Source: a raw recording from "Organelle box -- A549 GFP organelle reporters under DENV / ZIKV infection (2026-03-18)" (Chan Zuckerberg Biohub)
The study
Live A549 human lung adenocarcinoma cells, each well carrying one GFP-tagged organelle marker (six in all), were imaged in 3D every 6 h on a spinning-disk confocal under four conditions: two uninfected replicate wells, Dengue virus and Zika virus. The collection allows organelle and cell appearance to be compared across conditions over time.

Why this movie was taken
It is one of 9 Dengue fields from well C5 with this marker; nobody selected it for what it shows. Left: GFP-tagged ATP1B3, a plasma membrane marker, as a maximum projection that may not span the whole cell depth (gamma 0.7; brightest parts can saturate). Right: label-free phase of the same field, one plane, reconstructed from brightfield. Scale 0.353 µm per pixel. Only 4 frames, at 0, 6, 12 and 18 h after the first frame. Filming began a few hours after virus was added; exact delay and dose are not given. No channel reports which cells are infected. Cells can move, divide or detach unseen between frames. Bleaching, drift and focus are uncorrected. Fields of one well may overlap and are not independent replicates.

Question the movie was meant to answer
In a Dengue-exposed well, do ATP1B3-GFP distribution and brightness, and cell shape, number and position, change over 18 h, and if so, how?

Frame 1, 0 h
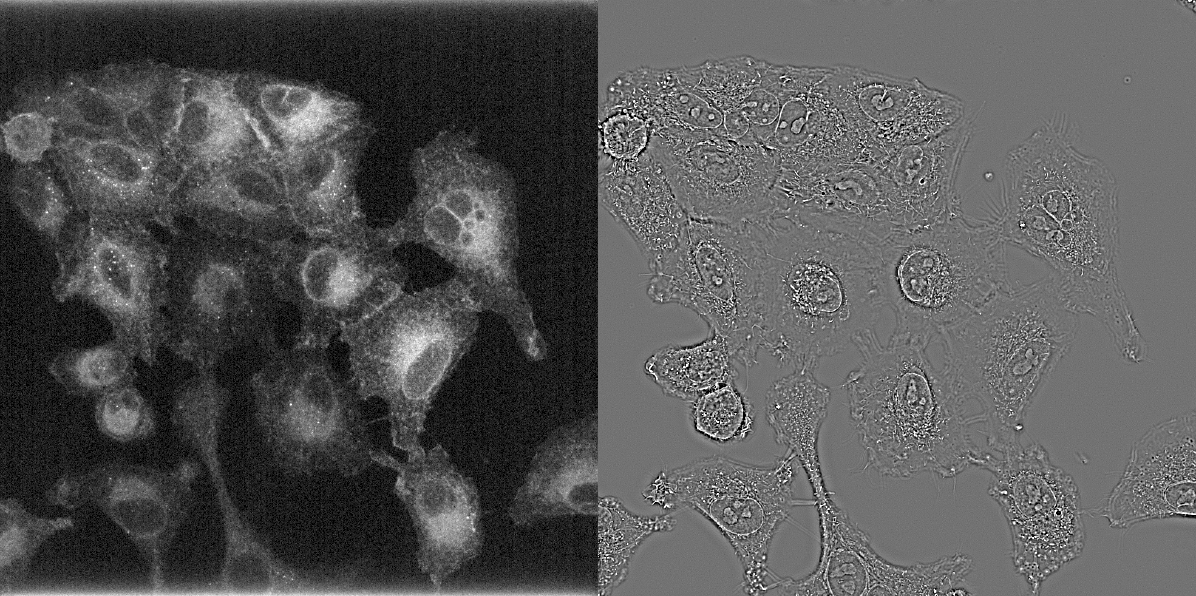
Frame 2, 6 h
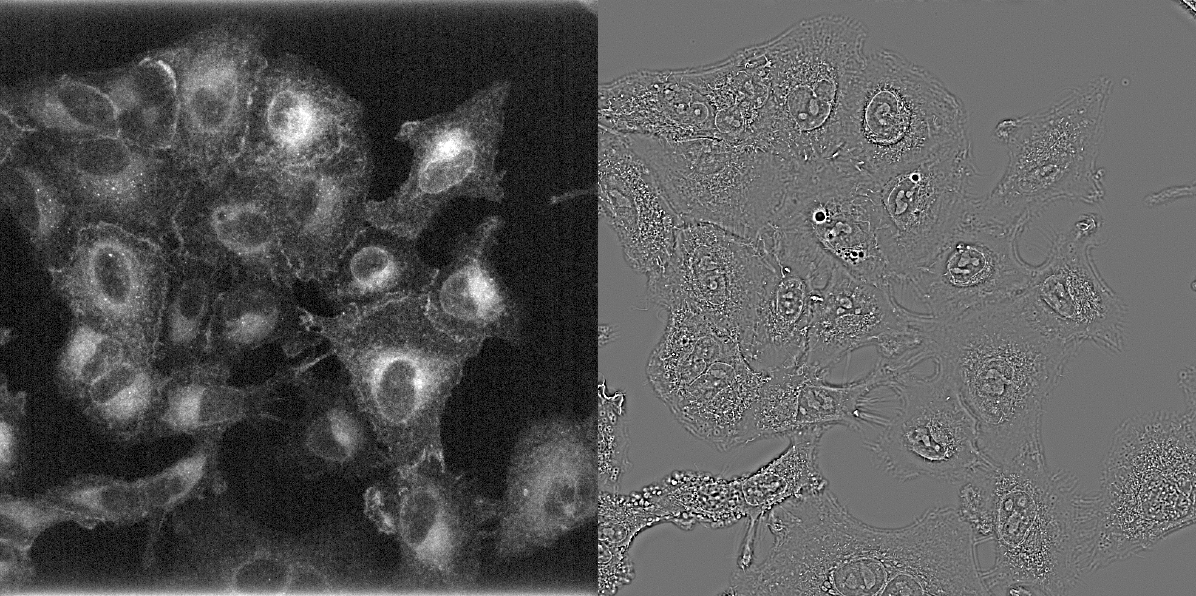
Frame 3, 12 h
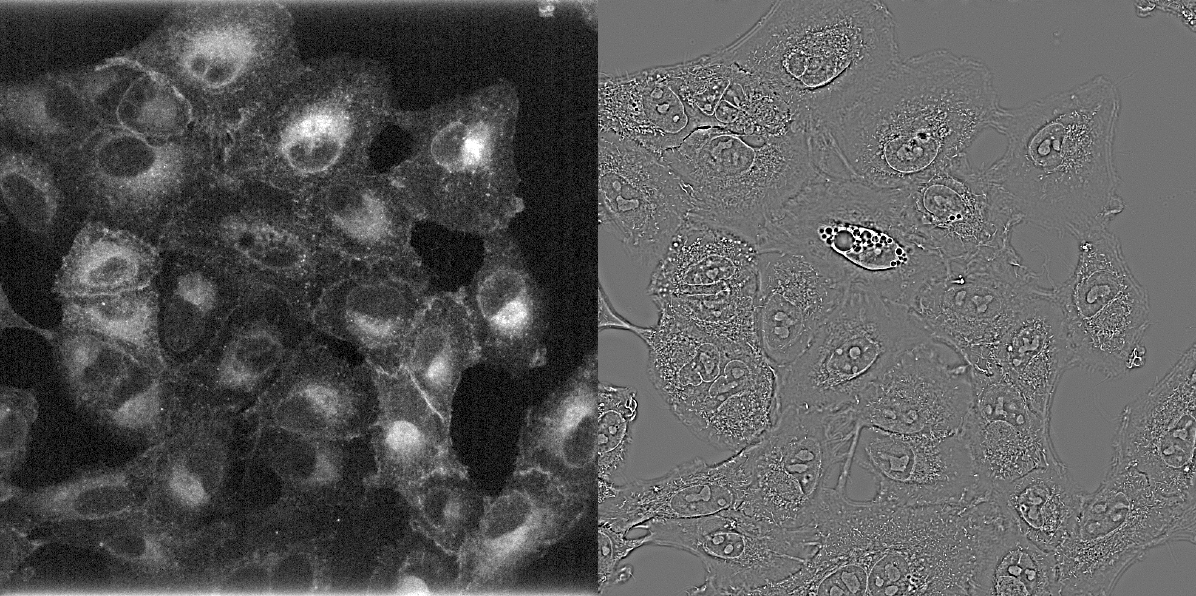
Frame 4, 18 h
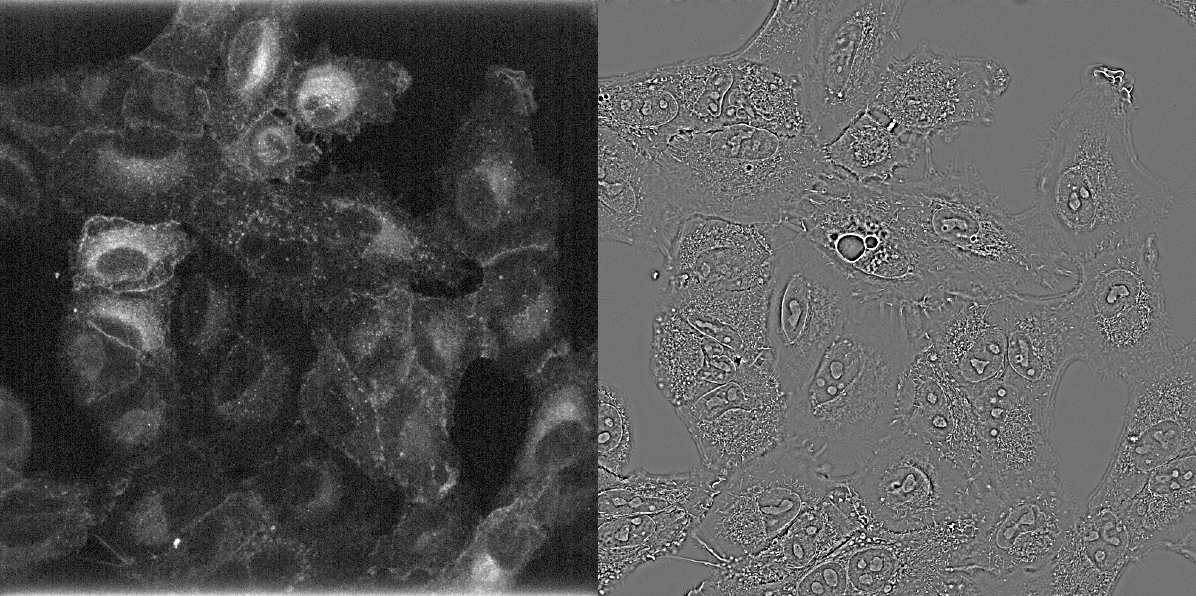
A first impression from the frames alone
Internal ATP1B3 pool dims late while thin edge seams and puncta remain visible. Seen: compact juxtanuclear patches that are bright at 12 h are much weaker at 18 h in many cells, while edges and puncta persist. The notes record a typical fall of about 22%, falls in two other fields of the same Dengue well, and no fall in three uninfected fields, which argues against schedule-wide bleaching. Inference: if the patch is newly made β3 in ER and Golgi, losing it before the edge pool suggests falling synthesis, or ER disposal of unassembled subunit, with a longer-lived surface pool. Known: flavivirus infection can repress host translation and stress the ER. A well-specific focus offset or incomplete depth coverage could mimic this.

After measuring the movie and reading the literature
Sodium-pump tag dims in most Dengue-exposed cells
In one Dengue-exposed well the fluorescent sodium-pump subunit ATP1B3 dims between 12 and 18 hours in 26 of 34 paired cells, against 9 of 30 in two uninfected wells, and the loss reaches beyond the internal pool; an earlier protein survey had already listed this protein at half its normal level in Dengue-infected A549 cells.

The tests that would settle the cause cannot be run here: no channel shows infection, the projection may not span the cell, and Dengue has one well.

The first reader saw bright ATP1B3 patches beside the nucleus fade between 12 and 18 h while edges and dots remained. The fade is real. With gamma undone and background removed, mean cell signal at 18 h is 0.73 of its 12 h value here, 0.77 and 0.69 in two other fields of the same well, and 0.76 in a Zika field; two uninfected wells give 1.00 and 1.02. Perinuclear signal falls by over 10% in 26 of 34 hand-paired Dengue cells against 9 of 30 uninfected cells. A patch-maximum measure gives a weaker contrast, 20 of 26 against 13 of 30. In the Zika field only 4 of 8 paired cells fall, so I do not extend the claim firmly to Zika.

That the internal pool goes first is only weakly supported. In this movie the brightest perinuclear part falls more than the rest of its neighbourhood (paired ratio 0.80, p=0.013), but the two other Dengue fields show no such difference. The faint cytoplasm falls as much as the brightest decile, and thin lines away from the nucleus fall to 0.70-0.85 in Dengue. Strong seams lose 9-22% in Dengue, 3-12% in uninfected fields. Bright dots do hold. No order of internal before surface can be read.

Could the imaging have made this? Bleaching on the shared schedule is excluded by the uninfected wells. Blur is unlikely: seam width is unchanged, and the test does detect added blur. A shifted or incomplete depth slab, or flattening of infected cells, would dim a maximum projection and remains possible; treatment also coincides with plate row. Unequal dimming of Dengue cells argues against a uniform offset. I put infection-linked loss of protein at about 0.6.

The mechanism is inference. Dengue represses host translation, also in A549 (PMC5225315), and unassembled Na,K-ATPase subunits are degraded from the ER (PMC8192048). The nearest paper I opened, a proteome of DENV-2-infected A549 cells at 28 h, lists ATP1B3 itself at 0.50 of mock in the nuclear extract (PMC3966871). Direction was therefore already in print, as one line of a table. The dataset record has no paper and does not report it.

What is left as new is the live timing, the unequal dimming of neighbouring cells and the persistence of dots. Whether dimming follows infection needs antigen staining, summed full-depth stacks and replicate wells.

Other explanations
1. Depth offset in the infected well, the max projection missing the tall perinuclear part (about 0.2). For: treatment coincides with plate row; the main movie's extra loss in the bright patch is what this would give; background rises at 18 h in infected wells, most in Zika (0.036 to 0.049). Against: seam width is unchanged (main 6.0 to 5.5 px, Dengue_5 5.5 to 5.75, Dengue_6 6.25 to 5.75; the same test reads 7.5-8.0 after a deliberate blur of these fields); nuclei stay dark relative to their surroundings (main 0.19 to 0.25, others level); Dengue cells differ more from one another than uninfected cells do (Levene p=2e-5). This argues against blur, not against a shifted or incomplete slab.
2. Cell flattening or crowding (about 0.1). For: light over the nucleus falls too. Against: uninfected cells also become more crowded without dimming. Infection-driven flattening is untested.
3. Selective loss of a short-lived internal pool with a stable surface pool, the first reader's reading (about 0.15, may overlap with the main explanation). For: main movie, p=0.013. Against: not in Dengue_5 or Dengue_6; thin lines away from the nucleus fall too.
4. Schedule-wide bleaching (<0.05): uninfected wells are level or rising; a well-specific light dose is not excluded.
5. Replacement of bright by dim cells (<0.1 as sole cause): paired cells dim themselves, though some pairings are uncertain.

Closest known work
PMC3966871 (opened at matching passages), nearest: SILAC proteomics of DENV-2-infected A549 cells, m.o.i. 5, 28 h. Table 2 lists ATP1B3 at 0.50 of mock in the nuclear extract (4 peptides); TGOLN2 and GOLM1 also fall and HSPA5 rises. Same cell line, virus species and protein, same direction. Differs: bulk, one time, no Zika, no location within the cell, native protein rather than a GFP fusion, and ATP1B3 was shown in the nuclear table only. Left as new: live timing, unequal dimming between cells, persistence of puncta.
PMC5225315 (opened at passages): flaviviruses repress host translation, measurable at 18 h in Huh7 and seen in A549; no Na,K-ATPase result in the passages read.
PMC8192048 (opened at passages): unassembled Na,K-ATPase subunits are kept in the ER and degraded; no virus.
PMC13705241 (opened at matching passages): West Nile virus proteome in Huh7; no match for Na,K-ATPase subunit names.
PMC7363852 (not opened): Na,K-ATPase inhibitors block Zika; drug targeting, not abundance.
PMC7073107 (not opened): high CO2 retains the pump's beta subunit in the ER of alveolar cells; opposite direction for the ER pool.

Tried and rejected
The phase mask in a check covered 97% of the field; its cell means were discarded and the mask rebuilt in a check. Fixed-threshold ridge length falls 26-52% in infected fields from 12 to 18 h but is biased by overall dimming, so threshold-free seam contrast was used. The mid/low power focus test was inconclusive (main 8.0 to 17.1) and was replaced by seam width with a blur control. Some patch/outer ratio medians in a check were undefined because faint outer rings reached zero or below; those p values are less secure. Searches on Na,K-ATPase in flavivirus infection and on ATP1B3 with viruses gave nothing closer than PMC3966871.

